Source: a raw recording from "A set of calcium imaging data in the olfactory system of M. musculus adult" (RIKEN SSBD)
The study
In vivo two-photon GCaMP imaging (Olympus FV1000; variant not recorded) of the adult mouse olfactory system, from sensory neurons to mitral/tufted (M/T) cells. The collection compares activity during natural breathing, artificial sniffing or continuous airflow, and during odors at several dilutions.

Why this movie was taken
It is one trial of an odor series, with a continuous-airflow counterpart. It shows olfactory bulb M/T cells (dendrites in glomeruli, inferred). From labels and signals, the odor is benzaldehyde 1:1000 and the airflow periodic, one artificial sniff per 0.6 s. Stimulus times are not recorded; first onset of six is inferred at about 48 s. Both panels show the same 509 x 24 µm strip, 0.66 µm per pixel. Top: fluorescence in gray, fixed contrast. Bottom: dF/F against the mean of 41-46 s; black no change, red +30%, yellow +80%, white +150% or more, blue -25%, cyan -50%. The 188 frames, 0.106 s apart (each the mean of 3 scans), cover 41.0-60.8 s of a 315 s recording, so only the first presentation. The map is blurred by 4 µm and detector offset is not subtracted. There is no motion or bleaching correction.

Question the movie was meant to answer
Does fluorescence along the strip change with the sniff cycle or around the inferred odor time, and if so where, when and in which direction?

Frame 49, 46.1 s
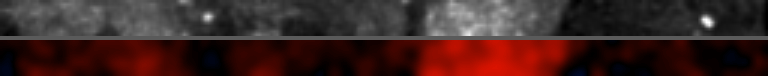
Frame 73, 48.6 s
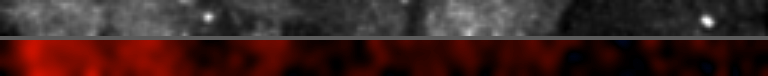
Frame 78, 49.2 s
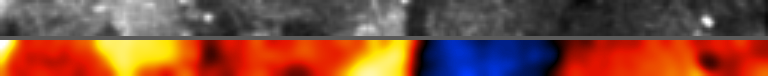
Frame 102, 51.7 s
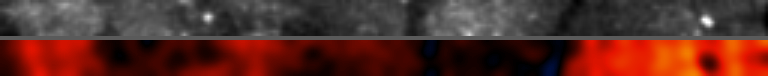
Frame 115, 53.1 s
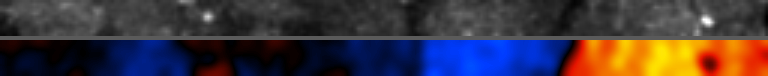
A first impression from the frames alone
Two odor bursts about 0.6 s apart, an interval reported to persist under continuous airflow. Seen: the neuropil crests at 49.3 s, collapses, and crests again at 49.9 s. Here the interval could simply be the sniff period. The earlier summary, however, reports the same interval in the continuous-airflow counterpart, where the sniff rhythm is nearly absent. Inference: the bulb may rebound at an intrinsic interval close to the sniff period (burst, inhibition, rebound), or odor delivery or residual nasal flow may carry a hidden pulse. Established: external tufted cells can burst at theta-range rates.

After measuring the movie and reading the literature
Odor onset evokes two bursts, steady air too
In one odor presentation under pulsed air, part of a mouse olfactory bulb flashed twice about 0.6 seconds apart, as two successive artificial sniffs would produce, but one presentation under steady air showed a similar pair whose cause these recordings cannot settle.

No cause could be tested here. Odor, airflow and breathing were not recorded, the sniff period was not varied, and each file holds one of six presentations.

What is seen is firm. At odor onset under pulsed air, the dim tissue right of the large glomerulus flares, falls and flares again: +2.48, +0.56 and +1.49 dF/F at frames 79, 82 and 85. The second flare exceeds the largest pre-odor rise in 8 of 8 blocks there, but in 0 of 17 blocks at the left. Averaging, motion and repeated frames do not explain it. Absolute sizes depend on an unknown detector offset.

The ordinary reading is two successive sniffs. The sniff period is 0.60 s and both crests follow the extrapolated left-hand sniff peaks by 0.08-0.09 s. I put this at about 70%, not higher. The third sniff gives no comparable crest, and all 13 of sniffs 7-19 give crests at 0.25-0.33 s rather than 0.07 s. The response therefore changes phase after the pair. An internal interval near 0.6 s would also have landed on the next sniff.

The first reader's comparison holds for the one continuous trial available. It has no sustained 0.6 s rhythm, yet odor onset gives two bursts, +4.42 and +3.54, peaking 0.63 s apart. The second burst is present in 16 of 17 left and 8 of 8 right-hand blocks; the large glomerulus shows neither (0 of 5).

Are the two pairs one phenomenon? Decay-corrected intervals, 0.61 and 0.63 s, cannot be separated at this frame rate. The different extent of the second burst argues against a shared cause but does not exclude it. Under continuous air, near-synchronous recurrence and similar maps (r=0.98, inflated by shared normalisation; 0.81 within the left) favour a doubled input, about 50%. Region-dependent intervals and the absence of a lasting pulse train favour rebound, about 35%. External tufted cells burst at about 2.5 Hz in slices, which makes rebound possible, not shown.

The nearest paper opened, PMC3027679, reports that pulsed nasal flow imposes a slow bulb rhythm and continuous deodorized flow does not. That matches the sustained part of both movies. What remains new is one onset pair under continuous air. The likely source paper could not be read and may already plot it. The next check is the other five presentations, with odor concentration and airflow logged.

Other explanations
(1) Burst, inhibition and rebound in the bulb, continuous movie: about 35%. For: only two large events, region-dependent intervals, deconvolved drive at or below zero between bursts in A and N1, faint third peaks in C and D near 50.97 s. External tufted cells burst at about 2.5 Hz in slices, faster than the 1.6 Hz implied. Against: near-proportional synchronous recurrence across regions. Untested: odor input.
(2) One shared intrinsic interval producing both pairs (a part of rival 1): about 20%, raised from 8% because the decay-corrected intervals (0.61 and 0.63 s) cannot be told apart and later N crests keep another phase. Against: burst 2 in 0/17 left blocks under periodic air but 16/17 under continuous. Sniff-driven inhibition could mask it at the left.
(3) Sniff pump still running in the continuous trial: about 5%. R2 at the 0.6 s period 0.00-0.15, although the same measure gives 0.82-0.93 pre-odor in the airflow-driven regions of the periodic trial.
(4) Motion, focus, repeated frames or display: below 3%.
(5) Chance fluctuation: below 1%.
The remainder, about 10% in each movie, is unknown or mixed causes.

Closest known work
Nearest opened: PMC3027679 (passages), rat, double cannulation: pulsed nasal flow imposes a slow rhythm on LFP and M/T cells; continuous deodorized flow never does (27 trials, 3 rats). Same: rhythm follows flow. Differs: no odor-onset pair in that test. Left as new: only the pair under continuous air, seen once.
PMC3432043 (opened, passages): slow patterning absent during continuous odor stimulation, intrinsic currents shape membrane oscillations; no onset pair in those passages.
PMC5776129 (opened, passages): external tufted cells burst at about 2.5 Hz in slices; cites Hayar 2004 on intrinsic theta bursting (PMC6793566, tried, not in the open collection). No odor.
PMC7378796 (opened, passages): sniff-locked GCaMP6f in M/T cells; supports the ordinary reading.
PMC6597857, PMC8059884 (opened, passages): inhalation-linked dynamics, suppression and biphasic responses; no constant-flow pair in those passages.
PMC8127944 (opened, passages): cites rebound in tufted cells after inhibition.
PMC13330860 (opened, passages): theta as a unit of odor processing in the human bulb; other species and signal.

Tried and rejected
Persistent hidden 0.6 s rhythm in continuous air: R2 0.00-0.39 in 3 s windows away from onset, the highest in the weak N signal before odor, amplitudes 0.00-0.10. Motion and repeated frames. Bright spot as independent reporter: ROI includes tissue. Half-rise interval difference (0.57 vs 0.63 s) as proof of two mechanisms: dropped, because decay-corrected centroids differ by only 0.02-0.03 s. Half-rise in periodic A-D: second peak weak or absent. A fixed N lag to every sniff: rejected, 2 of 19 sniffs at 0.07 s and 13 of 13 late ones at 0.25-0.33 s.

